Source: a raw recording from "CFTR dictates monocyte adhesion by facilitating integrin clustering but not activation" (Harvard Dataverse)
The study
The authors ask how the chloride channel CFTR, mutated in cystic fibrosis, affects monocyte adhesion and the integrins involved. Flow-chamber recordings were made on three days, with or without the chemokine CCL2 and with 0, 10 or 50 µM CFTR inhibitor.

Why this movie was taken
It is one of several fields of one condition, 50 µM CFTR inhibitor (compound and timing not recorded) without CCL2 (inferred from the folder label), on 2022-09-08. 'Rolling' is the assay name, not a description of each cell. Monocyte source is not recorded here; other folders use human blood monocytes. The paper describes a chamber coated with P-selectin and ICAM-1. Single panel, transmitted light with DIC-like relief; nothing is fluorescent and integrins are not labelled. Dark bands at top or bottom appear to be channel walls. Flow runs right to left (inferred from motion); shear stress and time since flow began are unknown. About 0.97 µm per pixel (inferred). 200 frames, 0.3 s apart, 0 to 59.7 s, every third raw frame; no registration or shading correction. Cell density differs between fields. The recording was not chosen for what it shows and may be uneventful.

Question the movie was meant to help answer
How do monocytes treated with CFTR inhibitor, without CCL2, behave on the coated surface under flow?

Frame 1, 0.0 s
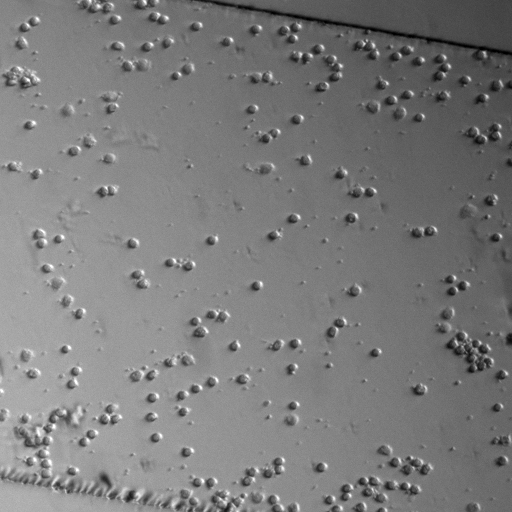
Monocytes in this chamber are performing the first steps of leaving the bloodstream. On vessel walls, and here on the coated surface, P-selectin binds PSGL-1 on the cell's microvilli through bonds that form and break quickly, so a cell carried by flow can tether and roll. ICAM-1 is the ligand for β2 integrins such as LFA-1 and Mac-1, which hold a cell firmly only once they shift to a high-affinity state, a shift normally driven by chemokines such as CCL2. With CCL2 absent and CFTR inhibited, the movie asks whether monocytes still pass through, roll, or arrest, and whether losing channel function alone changes integrin-dependent holding.

Many cells already occupy the surface, so capture has probably been under way for some time. Most are compact spheres with steep relief, as expected of monocytes that have not spread. A minority look broader and flatter with weak relief, and these may be spreading or damaged. Cells also sit in pairs, short chains and dense clusters, which could reflect capture by already adherent cells or clumping before entry. The small particles among them could be platelets, cell fragments or debris. A single frame cannot separate rolling from arrested cells, and integrin state is not visible.

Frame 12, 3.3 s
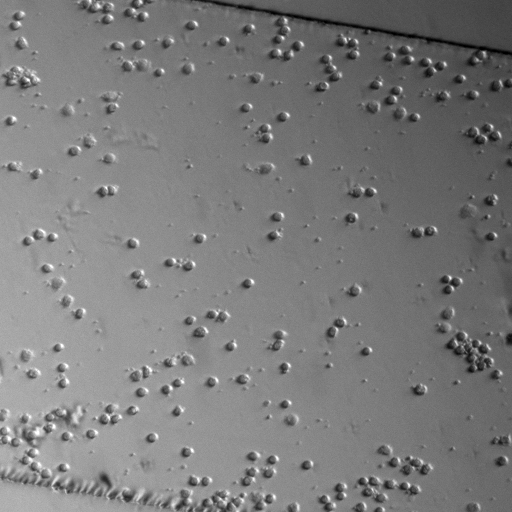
Two behaviours now separate: many round monocytes travel downstream while others hold their place in the same flow. The travellers mostly cover about 4 to 16 µm in 3.3 s, roughly 1 to 5 µm/s, in small successive steps. Such slow travel close to the surface fits rolling, with P-selectin–PSGL-1 bonds probably forming in front and breaking behind. Because shear is unknown, slow drift of settled cells cannot be excluded.

The holders include lone round cells, most broad, flat cells and two dense clusters, so arrest does not require visible spreading. β2 integrins on ICAM-1 could hold them even without CCL2, since in neutrophils P-selectin alone can activate these integrins under flow (PMC9692129), but so could durable selectin bonds or nonspecific sticking.

Groups behave differently: cells leave the crowd near the lower wall and continue downstream, so some groupings are temporary traffic. A rolling cell also comes up against a stationary one in mid-channel. One previously isolated cell is gone from its site by 0.6 s, leaving small particles, and probably detached. Without an untreated field, none of this can be assigned to CFTR inhibition.

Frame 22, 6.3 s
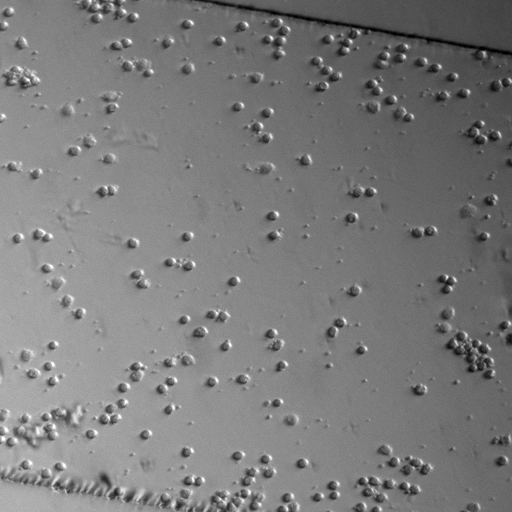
The monocytes stay split into rollers and holders, and this interval shows how the holders shape the rolling traffic. Most travellers kept going downstream, from about 4 to 13 µm in 3 s, with no clear switch from rolling to lasting arrest. Neighbours in the same stream differ several-fold in speed, which probably reflects differences in bond number or PSGL-1 display, though local flow could contribute.

Left of centre, a round cell stayed pressed against the upstream side of a holder for about 2.4 s. Between 5.7 and 6.3 s it swung around that holder's flank, while still touching it. The pause therefore looks like obstruction or a short-lived cell–cell bond, possibly L-selectin with PSGL-1, rather than integrin locking. Elsewhere, a roller closed up on a stationary cell and another slipped past one, so grouped cells should not be counted automatically as arrested. Lone holders remain the stronger evidence for firm attachment, which persists here without added CCL2.

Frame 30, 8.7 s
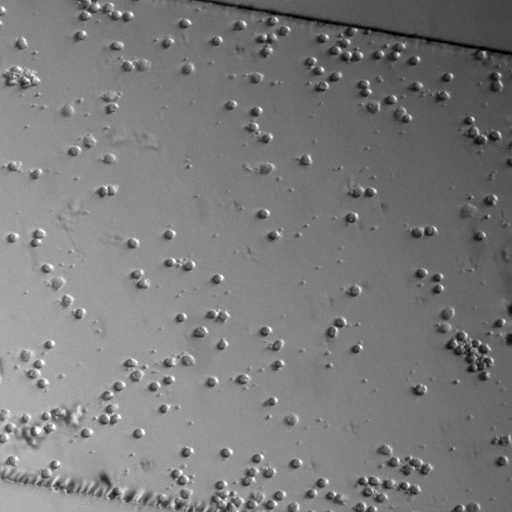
The rollers are still moving as individual cells, and no traveller clearly converts to firm arrest. A compact trio upstream of mid-channel, near the dense cluster at the inflow side, breaks apart: its leading cell jumps about 22 µm in 0.9 s and then almost stands still until 8.7 s, while the two others advance about 14 and 9 µm. That trio was therefore traffic rather than a bound aggregate. The burst, at about 25 µm/s, followed by a near halt fits loss of holding bonds and quick capture by new ones. The second cell lurches in the same 0.3 s as the leader, so a shared push is possible. Most other rollers travel about 4 to 12 µm, up to about 7 µm/s. Bond number probably contributes to this spread.

Holders keep diverting rollers. Above the debris near the lower wall, one roller meets a small stationary group, rides along its flank and moves off downstream. Another swings from a holder's upstream side to its flank by 7.2 s, then slows but stays in contact, as a weak cell–cell bond or local shielding from flow would allow.

Lone holders and broad, flat cells remain in place without visible new spreading, which fits stable adhesion but does not identify the molecule responsible.

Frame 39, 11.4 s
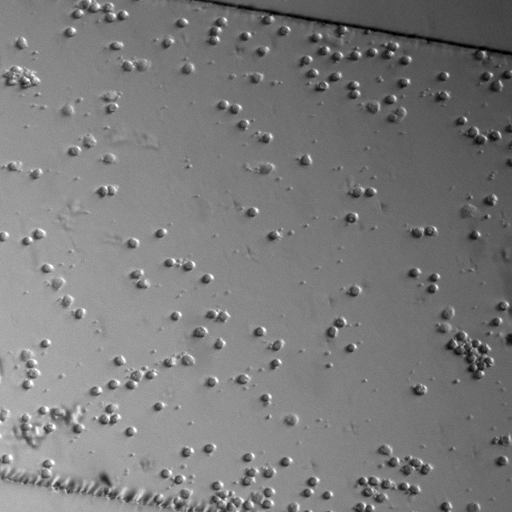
Holders are acting as obstacles that briefly stop rollers and then release them, and no roller clearly converts to lasting arrest. Upstream of the debris near the lower wall, one monocyte slows almost to a halt against a particle-decorated holder from about 10.2 to 10.8 s, then slips roughly 11 µm along its flank by 11.4 s. A second roller closes in behind it and also slows. Farther up, near the opposite wall, another passes from the upstream to the downstream side of a broad, flat cell.

These holders stay put throughout, so the contacts between cells give way before the holders' own attachment does. Physical obstruction, local shielding from flow or weak PSGL-1–L-selectin bonds could cause such pauses, without any integrin switch in the roller.

In mid-channel, a fast roller covers about 20 µm and catches a slower one that covers about 8 µm, forming a temporary pair. Speed differences alone can therefore create apparent clustering.

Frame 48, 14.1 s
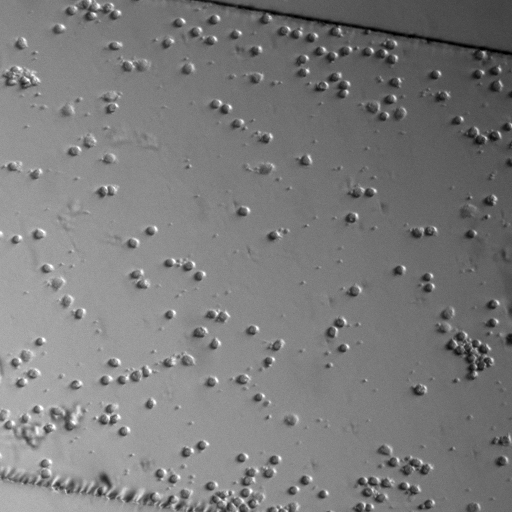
The monocytes keep rolling past fixed neighbours, and contact with a holder still does not turn into lasting arrest. At the particle-decorated holder, the monocyte that had slipped along its flank now creeps clear, covering about 9 µm in 2.7 s. The roller behind it slows to about 2 µm/s as it presses against the holder's upstream side and begins to turn toward the opposite flank. A cell farther downstream covers about 19 µm (7 µm/s), so the row here is a temporary queue around one anchored cell.

Near the downstream edge of the field, two rollers leave a column of four, while the two broader, flatter cells stay. Near the upper wall, a round cell separates from a broad, flat one in the same way. The rollers' contacts with these holders are thus weaker than the holders' attachment to the surface, as obstruction or brief selectin-type bonds would predict.

Most other rollers cover about 4 to 14 µm, and the lone holders do not move. Stable attachment and rolling therefore coexist without CCL2, but integrin state remains unknown.

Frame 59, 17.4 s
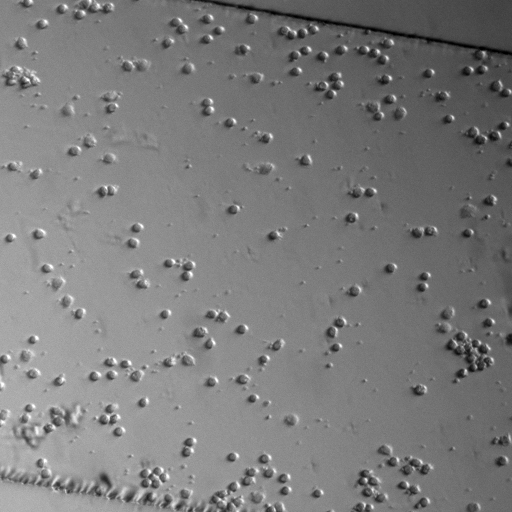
Rollers are still slipping past anchored monocytes, and none clearly arrests. At the particle-decorated holder, the roller that had slowed to about 2 µm/s passes the flank and comes free, covering about 20 µm in 3.3 s. Its recovery argues that the slowdown was obstruction or a brief cell–cell bond, not the onset of integrin locking. In mid-channel, another roller slides beneath a holder at about 4 µm/s with little pause, so contact does not always brake a cell.

The dense cluster near the inflow side holds overall, but one cell at its lower edge moves about 10 µm downstream, so not every member is equally anchored.

Near the lower wall, a packet of about four cells sweeps out of the wall-side crowd at 15.9 s. It travels together for roughly 50 µm in about a second, far faster than the rollers, and runs into two slow cells to form a compact group of six by 17.4 s. The packet probably moved as a bound aggregate with few surface bonds. Whether the new group is held by the surface or merely passing cannot be judged yet.

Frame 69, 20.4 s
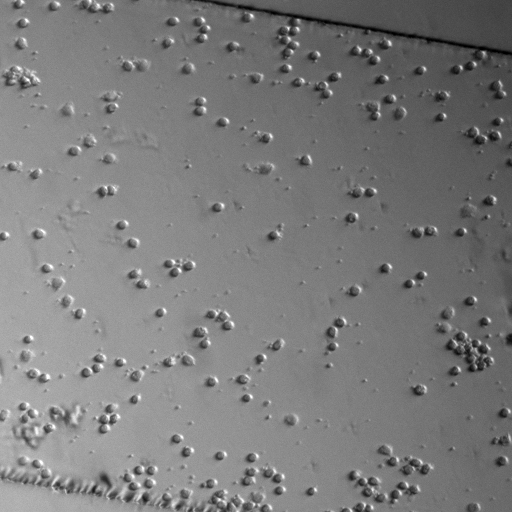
The six-cell group near the lower wall turns out to be moving traffic: it loosens and its members shift roughly 6 to 17 µm downstream, so the surface did not capture it as a unit. The cell at the lower edge of the dense inflow-side cluster likewise peels clear, while the cluster itself stays.

Contacts with holders still slow rollers without clearly arresting them. Just inside the lower wall, a roller creeps only about 3 µm over a stationary neighbour in 1.5 s, then covers about 9 µm in the next 1.5 s once past it. The anchored cell does not shift. Release of a brief cell–cell bond, or re-entry into unobstructed flow, would both explain that speed-up.

Beside the small trio near the debris, another roller slows from about 8 to 3 µm/s while touching the lower holder. This is the closest approach to arrest here, but obstruction or a transient bond remains as likely as integrin engagement until it is seen to stay.

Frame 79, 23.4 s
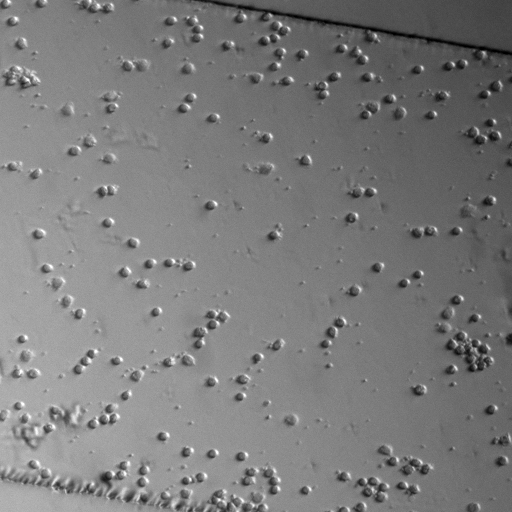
The roller that had slowed to about 3 µm/s beside the small group near the debris was not arresting. It slides about 9 µm around the lower holder by 21.9 s, then creeps at roughly 1 µm/s just off that holder's downstream side. Shelter in the holder's wake, a lingering cell–cell bond or fresh bonds to the surface could each explain this second slowdown, so it remains a candidate for arrest and nothing more.

A mid-channel roller shows obstruction and release more fully. It is almost stalled beneath a holder until 21.3 s, slips past at over 20 µm/s, then settles to about 6 µm/s. That brief surge fits rapid loss of the restraining contact before surface rolling resumes, and the holder does not shift.

Firm holding itself begins to fail just downstream: one member of a stationary pair, fixed for the first 20 s, starts moving at 20.7 s and creeps about 9 µm by 23.4 s, while its partner stays.

Other rollers mostly cover 4 to 13 µm, while most lone holders and both dense clusters stay anchored. Slow phases at these contacts are therefore often reversible, and speed alone does not reveal integrin engagement.

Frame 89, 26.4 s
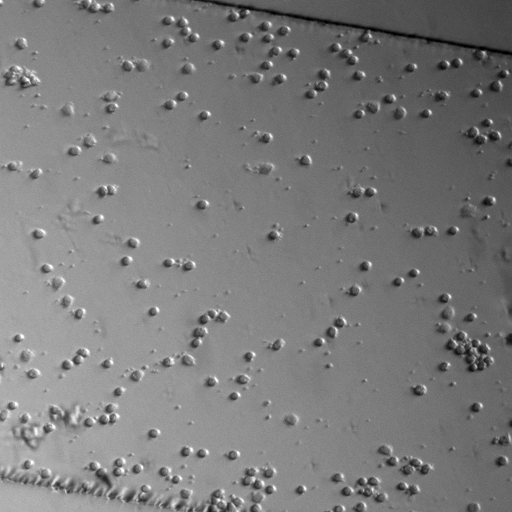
Firm holding now ends in release rather than arrest. In mid-channel, the former holder that began to creep keeps moving at about 2 µm/s until 24.9 s and is gone by 25.2 s, with no cell matching it farther downstream. It probably lost its last surface bonds and re-entered fast flow. Between 24.9 and 25.5 s, the roller just upstream of it jumps about 13 µm, then slows to about 6 µm/s. A shared disturbance, such as a hit from a passing cell, is possible, but none is visible.

A second holder, near the upper wall, stays fixed until 25.5 s and then slides about 11 µm over a stationary neighbour by 26.4 s. Holding for many seconds thus need not be permanent.

The candidate for arrest near the debris is still moving, covering about 3.5 µm in 3 s, and a gap has opened between it and the holder. A lasting cell–cell bond now seems less likely, while wake shelter or surface bonds remain plausible.

In the column left of centre, one roller slides about 9 µm past holders that stay fixed. Strong attachment and rupturable rolling contacts still coexist, with no clear conversion to arrest.

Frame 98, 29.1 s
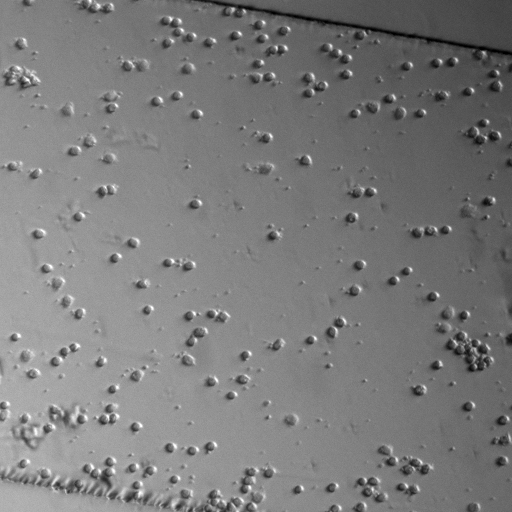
Holders are losing their grip, in two ways. In the row of particle-decorated cells left of centre, a round monocyte keeps its place until about 27.6 s, creeps to roughly 5 µm from its start by 28.8 s and is gone at 29.1 s. In that frame a faint streak runs over 100 µm downstream from its site, most likely the cell itself being carried off. Creep before loss fits bonds failing a few at a time until the rest cannot bear the drag. Once free, it moves at hundreds of µm/s, so the slow travellers here are probably bound rollers rather than drifting cells.

Near the lower wall, a lone round holder fixed since the start breaks loose at about 27 s, just as a roller touches it, and rolls about 15 µm by 29.1 s. Contact can therefore probably dislodge a holder as well as slow a roller. Whether selectin or integrin bonds failed is not visible.

The arrest candidate near the debris also fails the test: it travels about 7 µm, faster than before, and reaches the debris. In the column left of centre, one roller moves about 14 µm clear of two holders, while a lower one creeps only about 5 µm. Most lone holders and both dense clusters remain.

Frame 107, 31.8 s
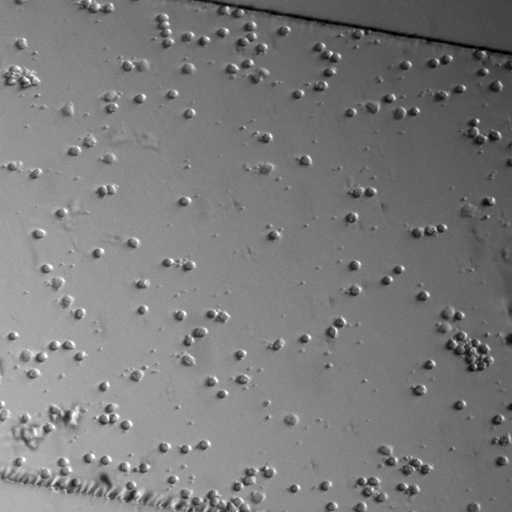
A monocyte now shows a skip: its holding bonds probably fail, flow carries it, and new bonds catch it downstream. Upstream of the chain of three cells on the outflow side, it creeps about 4 µm between 29.1 and 31.2 s (roughly 2 µm/s), is already moving at 31.5 s and sits about 17 µm farther on at 31.8 s, at least tenfold faster. Being seen part-way makes replacement by another cell unlikely. Fast-forming P-selectin–PSGL-1 bonds would allow such recapture.

Near the lower wall, one creeping cell also hops about 13 µm between 31.2 and 31.5 s, so a brief flow disturbance or passing cell may have contributed. Most rollers nearby show no such jump, arguing against a field-wide flow surge.

The former arrest candidate merges with the debris and can no longer be judged. In the column left of centre, the lower roller creeps only about 3 µm beside its holder. Most lone holders and both dense clusters stay attached, and no roller clearly arrests.

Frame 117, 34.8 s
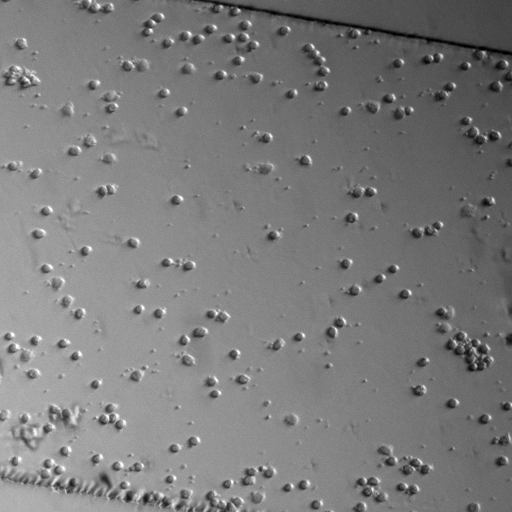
Rollers skip again: they lose their holding bonds, travel fast and are caught downstream. Near the lower wall, below the debris, a monocyte creeps at about 3 µm/s until 33.9 s, smears along the flow at 34.2 s and is sharp again by 34.5 s, about 14 µm farther on. That glimpse in transit strengthens the earlier skip reading over departure and replacement, and fits rapid P-selectin–PSGL-1 recapture.

Toward the outflow, another creeps up to a broad, flat holder until 34.2 s, then appears past it, about 25 µm downstream, at 34.5 s. Left of centre, an unobstructed roller advances about 11 µm in the same 0.3 s, so holder release cannot explain every skip. Shared timing could mean local disturbances, but most neighbours keep their pace.

Recapture is not guaranteed: the leading cell of three near the lower wall, a holder until about 27 s, is gone by 32.4 s, with no match downstream. It thus passed from holding through rolling to loss in about 5 s. Most lone holders and both dense clusters persist, and no roller clearly arrests.

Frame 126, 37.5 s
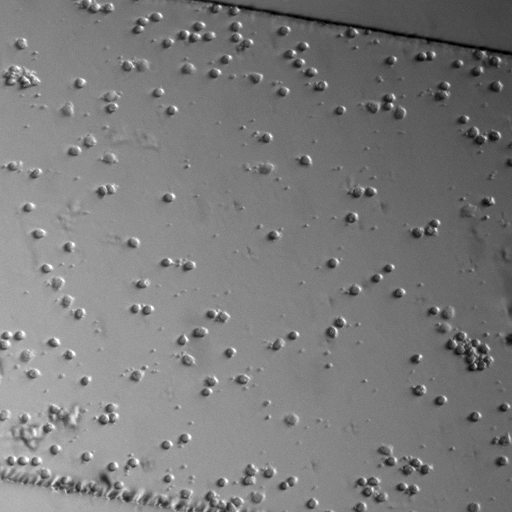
Short-lived bonds keep letting rollers go, here after a stall as well as during steady travel. Beside the anchored trio upstream of the debris, a monocyte creeps only about 4 µm until 36.3 s and is gone by 36.6 s, with no clear match downstream. The trio does not shift, so the lost cell's restraint was weaker than its neighbours' hold on the surface.

Between 36.0 and 36.6 s, two slow cells near the lower wall each appear about 20 µm farther on and end up in a row behind a third. This is probably another paired skip with recapture, with one cell smeared in transit at 36.3 s; the shared timing points to a local disturbance, though the two may have changed order.

Contact can also brake a roller against a moving cell: left of centre, one slows from roughly 8 to 2 µm/s as it catches a creeping neighbour. Near the upper wall, a chain of rollers spreads apart beside a fixed holder. Most lone holders and both dense clusters persist, and no roller clearly arrests.

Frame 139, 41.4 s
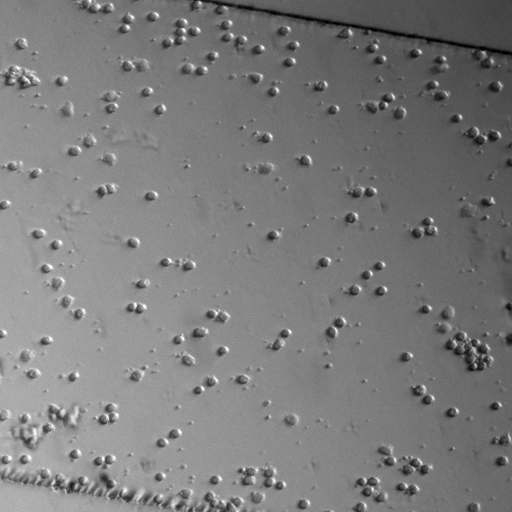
Rolling bonds keep failing cell by cell. Just upstream of the broad, flat holders at the outflow side, a monocyte creeps about 7 µm until 40.2 s (roughly 2.5 µm/s) and is gone by 40.8 s, with no match downstream. A neighbour within about three cell widths keeps creeping at about 3 µm/s, so a general flow surge is unlikely. Its own P-selectin–PSGL-1 bonds probably gave out, though an unseen collision could have helped.

Contact again brakes moving cells. Near the lower wall, one roller covers about 11 µm between 38.7 and 39.6 s, most of it in a single 0.3 s hop, then drops to its neighbour's slow pace once the two nearly touch. Another roller creeps into the debris and slows there, without demonstrating integrin arrest. Two more close up on the three holders near the lower wall, making a group of five whose stability is untested.

Most lone holders, the trio and both dense clusters stay put. Firm attachment persists without CCL2, but no roller clearly joins it through the surface alone.

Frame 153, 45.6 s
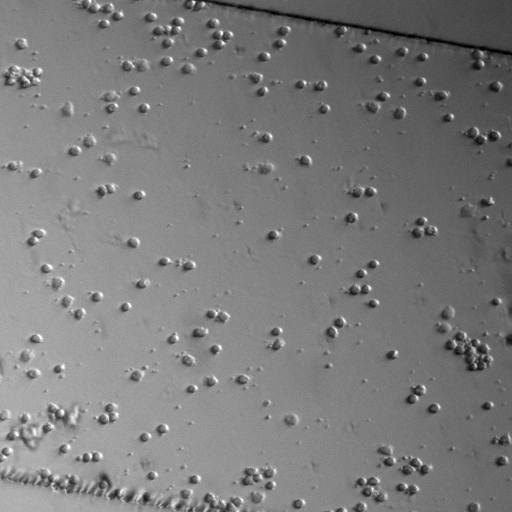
Two skips now show the same cycle of bond failure, fast carriage and recapture. Upstream of mid-channel, a monocyte leaves its track after 42.0 s and by 42.3 s probably reappears about 35 µm downstream, then creeps at only about 2–3 µm/s. New surface bonds, probably P-selectin–PSGL-1, seem to have caught it, although it also sits near other cells.

Left of centre, a touching pair creeps together at roughly 1–2 µm/s until 43.5 s. By 44.1 s one cell is about 25 µm ahead. The leader continues along its own track without a break, so the trailing cell is the one that skipped past it. The separated cell then rolls at about 4 µm/s, so these neighbours were not durably bound.

In the lower-wall group of five, the three holders stay while the two rollers shift about 10 and 12 µm. A cell also emerges from the debris, so its slowing there was probably obstruction. No roller clearly arrests.

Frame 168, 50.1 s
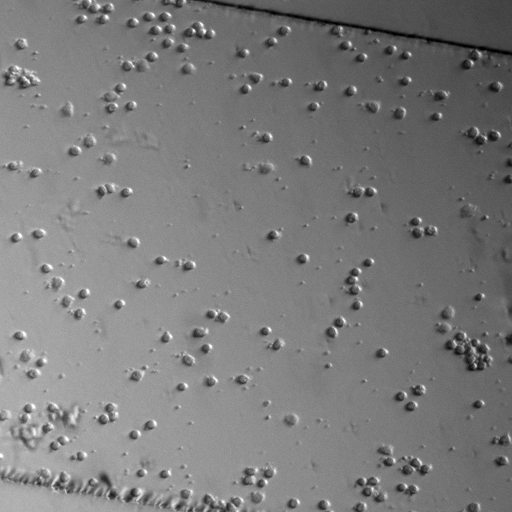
Obstructed rollers are being released and caught again downstream. A monocyte lodged at the debris leaves between 48.3 and 48.9 s, and a cell appears about 27 µm farther on, then moves at roughly 5 µm/s beside another cell. This is probably the same monocyte regaining surface bonds, which would mean the debris had blocked it without lasting integrin arrest.

Below, a touching pair creeps until 46.5 s. At 46.8 s the trailing cell is caught beside its leader, about 11 µm from where it was, and by 47.1 s it is just ahead, so it skipped around its neighbour. It advances about 12 µm more between 48.6 and 49.2 s and closes on a third cell, so partners keep changing.

Firm holding also ends. Beside the broad, flat cell at the inflow side, a particle-decorated monocyte that had scarcely moved creeps about 5 µm from about 46 s and is gone by 49.8 s. Near the upper wall, a holder fixed for some 44 s has begun to roll and covers about 30 µm in this interval. Whether selectin or integrin bonds failed is not visible.

Right of mid-channel, another roller swings onto a holder's flank without displacing it. Most holders and both dense clusters persist, and no roller clearly arrests.

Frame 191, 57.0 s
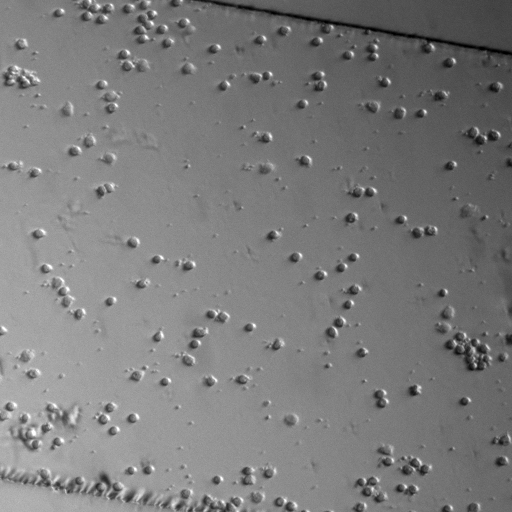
Contact-held monocytes are letting go again, including one from a group that had looked anchored. The trio upstream of the debris loses its third cell after 50.7 s: it is about 17 µm downstream at 51.0 s, reaches the debris about 40 µm away by 51.6 s, and has left that spot by 52.8 s. It had scarcely moved for 50 s, so a long hold again ended in fast release and brief recapture. The other two keep their place.

Two more rollers creep into contact with holders and then vanish. One crawls about 8 µm between a broad, flat cell and a round holder at the outflow side until 53.1 s; another closes on a stationary pair farther up and is gone by 56.1 s. The holders keep their place, which fits obstruction or weak cell–cell bonds.

A roller lodging between two holders left of centre slows to about 1.5–2 µm/s but keeps moving. Most lone holders and both dense clusters persist, and no roller clearly arrests.

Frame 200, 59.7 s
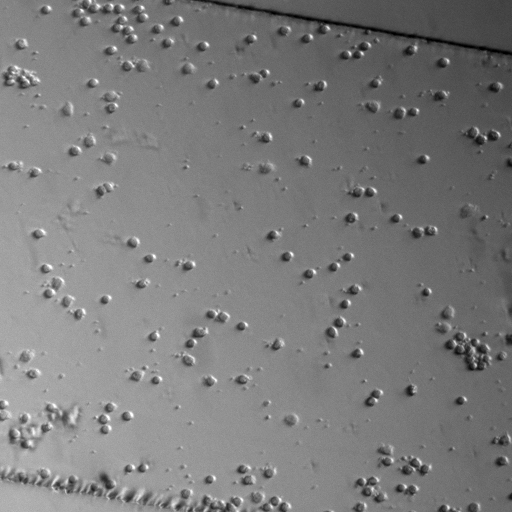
The monocytes end the minute still exchanging partners. At the outflow side, the roller squeezed into a chain of holders works free, covering about 15 µm in 2.7 s, while those holders stay put. Upstream of mid-channel toward the lower wall, a vertical pair shears apart as one cell advances about 11 µm and the other about 3 µm.

Bonds also fail outright. Near the upper wall, the former holder that began rolling slides past a fixed neighbour, smears at 58.2 s, sits about 16 µm farther on at 58.5 s and is gone by 58.8 s, when a faint streak runs downstream from that spot; the neighbour does not shift. A creeper below the debris reaches it by about 59.4 s and merges with cells that shift there. Left of centre, the roller between two holders slows to about 1.4 µm/s, yet still moves.

Most lone holders and both dense clusters persist. Over this minute, CFTR-inhibited monocytes without CCL2 include slow, rolling-like travellers and durable holders; some holders rolled off or detached, but no traveller clearly arrested on open surface. Without matched controls or integrin readout, none of this can be attributed to CFTR inhibition.

